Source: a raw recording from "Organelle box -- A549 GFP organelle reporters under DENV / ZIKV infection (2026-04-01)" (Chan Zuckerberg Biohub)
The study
Live human lung adenocarcinoma cells (A549), each well carrying one GFP-tagged organelle marker (SEC61B, TOMM20, EEA1 or CLTA), were imaged in 3D every 6 h on a spinning-disk confocal. Wells were uninfected or given dengue or Zika virus, with two replicate wells per condition for this marker.

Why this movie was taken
It is one of 17 Zika fields with the CLTA marker, from well D5; it was not chosen for what it shows. Left: GFP-CLTA, a marker for clathrin-coated vesicles, as a maximum projection that may not span the full cell depth (gamma 0.7; the brightest parts can saturate). Right: label-free phase, one plane. Scale 0.352 µm per pixel. There are four frames, at 0, 6, 12 and 18 h after the first; filming began a few hours after virus was added, exact delay and dose not given. No channel reports which cells are infected. Cells can move, divide or detach unseen between frames. Bleaching, drift and focus are uncorrected. Fields of one well may overlap and are not independent replicates.

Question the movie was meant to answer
In a well given Zika virus, do the clathrin reporter's distribution and the cells' number, shape or arrangement change over 18 h, and is any change distinguishable from uninfected wells?

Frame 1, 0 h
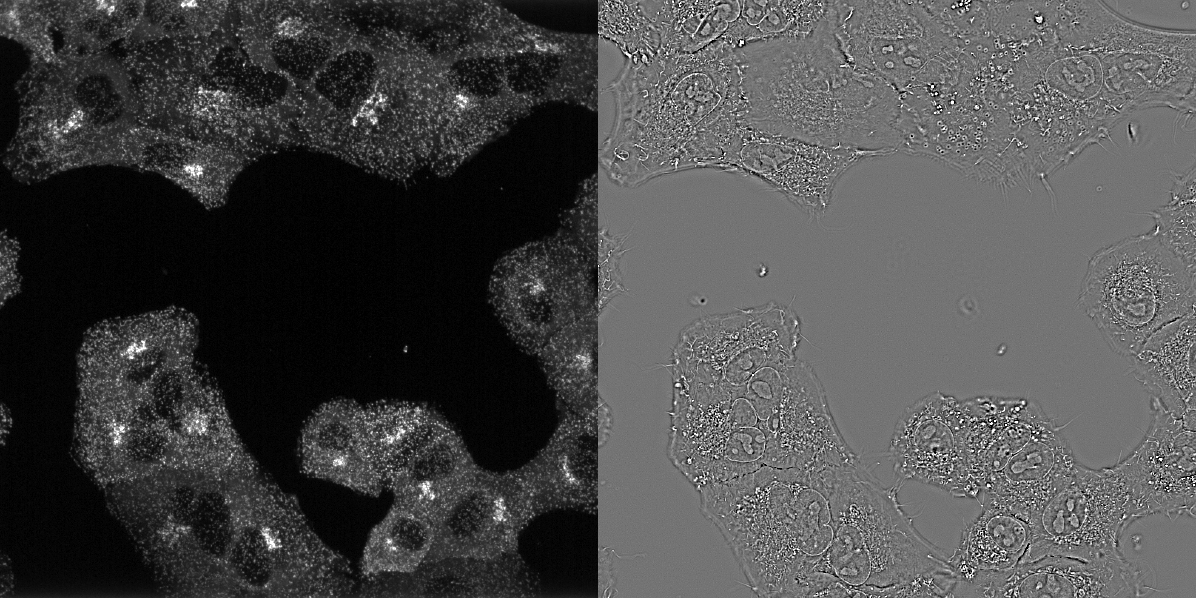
These A549 lung epithelial cells run a constant membrane traffic that clathrin helps to carry. Clathrin light chain A binds heavy chains in three-legged triskelia, which assemble into coats that bud vesicles from the plasma membrane, the trans-Golgi network and endosomes, then disassemble and return to a cytosolic pool. GFP-CLTA reports all of these at once: fine puncta scattered to the cell margins are probably mostly plasma-membrane pits and endosomal coats, the dense cluster beside most nuclei is probably trans-Golgi and nearby endosomal clathrin, and the haze between them is unassembled protein. Nuclei largely exclude it, though puncta above or below them project over the dark ovals.

In other work, Zika virus enters cells largely by clathrin-mediated endocytosis and later remodels the ER into replication sites, so the experiment asks whether the clathrin system or the cells themselves change as infection proceeds.

At this point, a few hours after virus was added, the cells look healthy: they lie flat in cohesive islands around open substrate, with intact nuclei, clear nucleoli and thin protrusions or retraction fibres at free edges. Entry may already be over in some cells, but no virus is labelled, so this compact, polarised clathrin pattern is a starting point rather than evidence for or against infection.

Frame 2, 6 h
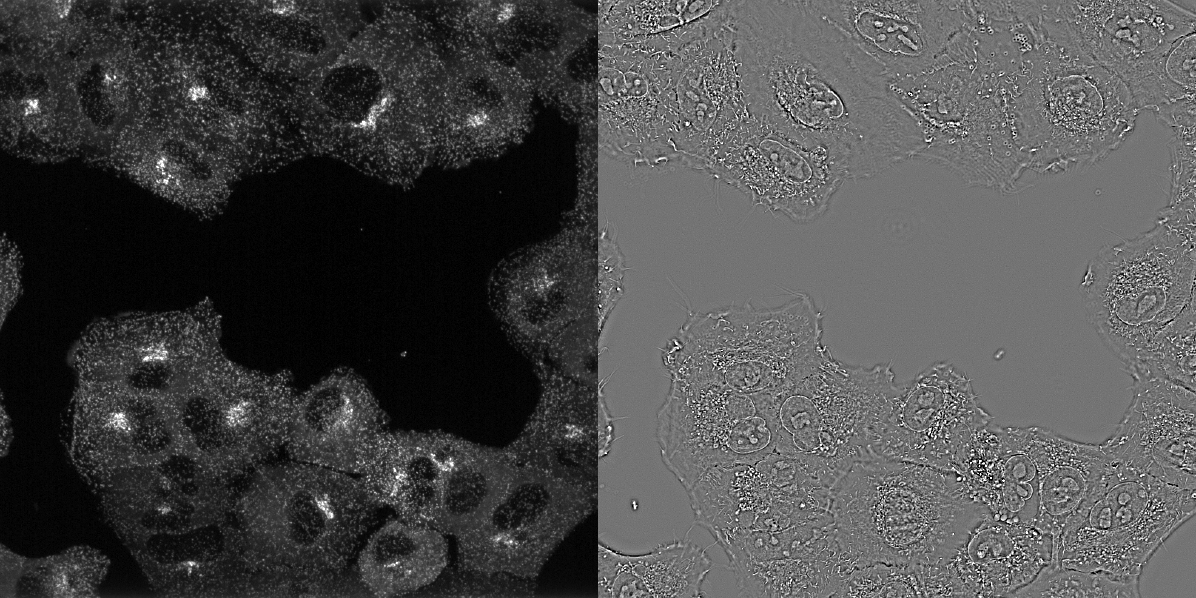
The cells are closing the open substrate between their islands. The two lower islands, which met only at a narrow tip before, have now joined along their flanks, leaving only narrow slits where their margins meet; the upper sheet has also met the cells on its right, closing the bay that ran between them. A549 cells probably do this by pushing out actin-rich lamellipodia, gripping the substrate and then forming contacts with neighbours. Ruffled, puncta-studded margins on the free side fit active edges, but six hours between frames hides the route and any divisions, so individual cells can be matched only tentatively.

The clathrin system kept its organisation while the cells moved. Most cells still have a compact juxtanuclear GFP-CLTA cluster, probably trans-Golgi and endosomal coats, with puncta reaching the margins. One crowded cell at the junction is denser in bright puncta than its neighbours, as a cell nearby was before; greater thickness or higher expression could explain that as well as altered traffic. Its nucleus is deeply lobed.

Nuclei elsewhere look intact, with clear nucleoli and no obvious cell loss. Uninfected A549 cells also migrate and merge, so nothing here points specifically to Zika.

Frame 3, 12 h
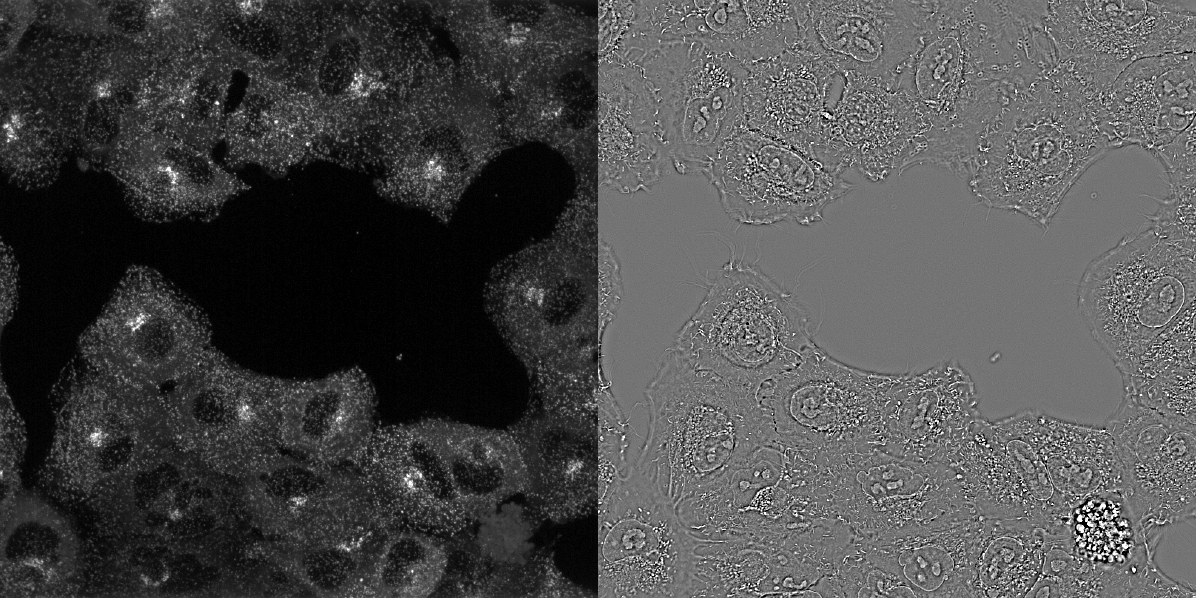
One cell has probably died beside the lower island. A compact body about 16 µm across, packed with refractile, bleb-like beads, now sits near the island's free right edge, where the cells were flat at 6 h. Its GFP-CLTA is a smooth haze, about as bright as the cytosol of its brighter neighbours but without puncta or a cluster, as if coats had come apart and left clathrin in the soluble pool. Its form suggests apoptosis, in which actomyosin contraction drives blebbing, but no death marker confirms that. Zika can kill cells, yet uninfected cultures also lose some, and this body could have drifted in.

The survivors keep moving: the lower island has joined the cell at its lower left, and its free edge has smoothed into a concave arc. In the upper sheet, slits opened between cells. Two cells flanking one slit have scattered puncta, some unusually bright, and no compact cluster; at 6 h a single broad cell with one nucleus and a compact cluster appeared to occupy that area. They are probably new daughters still rebuilding their Golgi, since a similar cluster-free pair also appears in an uninfected well, though stress or infection-altered traffic could look alike. Most other cells keep their juxtanuclear clathrin, so there is no field-wide reorganisation.

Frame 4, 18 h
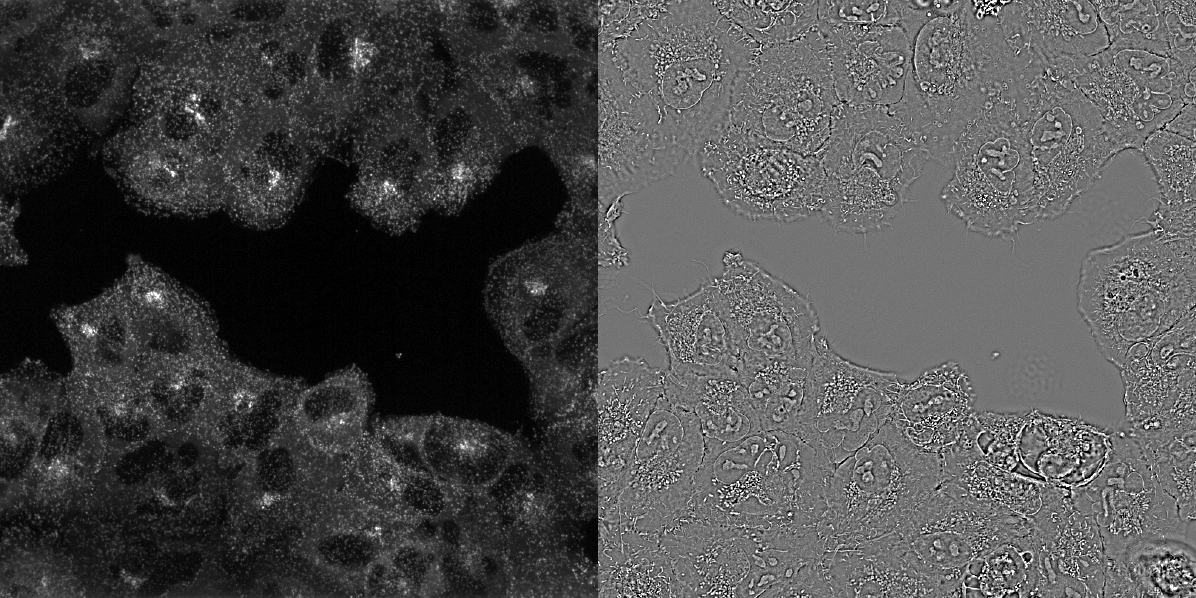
The cells kept spreading into open substrate and packed closer together. In the lower island, the cleft toward its left-hand neighbours has partly closed, two nuclei now lie side by side in the peninsula where one sat before, and the cells deeper in are more crowded. Division or inward migration could explain this; no mitosis was caught. Several crowded nuclei are deeply lobed, as some are in uninfected wells. The upper sheet's slits have closed, and the cells now along that edge have compact clathrin clusters. If they include the two with scattered puncta, that change was reversible, but I can't match them confidently.

The beaded body has left its place, and living cells with GFP-CLTA puncta cover it. A rounded, granular body now lies out of focus about 25 µm away, with no distinct GFP-CLTA of its own; it may be the same corpse lifting off above the imaged depth, or another cell. More refractile, beaded material has appeared at the upper edge of the field. At the lower island's edge, a cell has acquired thick refractile contours and rounded compartments, and GFP-CLTA outlines an oval about 25 µm long with puncta and a central cluster inside. It may be rounding up, vacuolating, overlapping a neighbour or enclosing one. In other work Zika causes vacuolation in some cells (neural progenitors, PMC7697661), but this one is not identifiably infected.

Most other cells keep their clathrin organisation.

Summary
A549 cells use clathrin to bud vesicles from the plasma membrane, trans-Golgi network and endosomes. GFP-CLTA reports these coats as puncta and as a juxtanuclear cluster, over a haze of unassembled protein. At 0 h the cells formed flat, cohesive islands with this polarised pattern. By 6 h the two lower islands had joined along their flanks and the upper sheet had met its right-hand neighbours, probably through lamellipodial spreading and new cell contacts. At 12 h a beaded, probably apoptotic body showed only smooth GFP-CLTA, slits had opened in the upper sheet, and two cells there had scattered puncta without a compact cluster. By 18 h the slits had closed, the lower island was more crowded, and bare substrate had fallen from about 45% of the field to about 24%. The beaded body had left its place; a rounded refractile body about 25 µm away could be it, lifting off, or another cell. One edge cell had refractile, rounded compartments. Most cells kept their clathrin organisation throughout.

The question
This movie answers the question partly. Cell arrangement clearly changed: islands merged and cells spread and crowded. Cell number within the field probably rose, but migration and division cannot be separated. Shape changed markedly in a few cells, at 12 and 18 h. Clathrin distribution did not visibly shift across the field; the departures were the two cells with scattered puncta and the beaded body, both at 12 h.

Set beside three fields from two uninfected wells, no change stands out as Zika's. Cell cover rose by about 20 points here and by about 14 to 29 there. The brightest GFP-CLTA signal fell by about 29% here and 16 to 25% there, a small difference that bleaching or focus could produce. Cluster-free cell pairs, lobed nuclei and refractile bodies also occur uninfected. Most uninfected refractile bodies examined kept puncta, though one small one had only smooth haze; a field from the second Zika well had three large beaded, smooth-haze bodies at 18 h. That hints at more death with virus, but fields are few, infected cells are unmarked, and another field of this movie's own well had no comparable cluster of beaded bodies. In other work, Zika-infected A549 layers began to round up and lose impedance around 24 h after infection at one infectious unit per cell, later at lower doses (PMC9431523), so 18 h of filming may end near the onset of damage.

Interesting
1. The beaded body at 12 h kept smooth GFP-CLTA but no puncta, as did the beaded bodies in the second Zika well. Coats may disassemble before the membrane becomes permeable, though out-of-focus height could hide puncta. Death is likely, the order of events speculative. Imaging every few minutes with annexin V, a caspase reporter and a membrane-impermeant DNA dye, in many fields of each condition, would test it.

2. The edge cell at 18 h, close to where that body lay, has rounded compartments and an oval GFP-CLTA outline around a clathrin cluster. It could be engulfing a corpse or live neighbour, overlapping one, vacuolating, or rounding up. Confidence in any one is low. A membrane dye, lysosomal marker and full z-stacks, followed by viral envelope staining, would separate these.

3. Two neighbouring cells at 12 h had scattered, sometimes bright puncta where one cell with a compact cluster seemed to lie at 6 h, and cells there at 18 h had compact clusters. This is probably Golgi reassembly after division, since a similar pair appears in an uninfected well; confidence is moderate because identity is uncertain. Zika can also make the Golgi hard to see, as in infected glioblastoma cells (PMC8435300). Faster imaging with nuclear and trans-Golgi markers, plus an infection reporter, would distinguish the two.

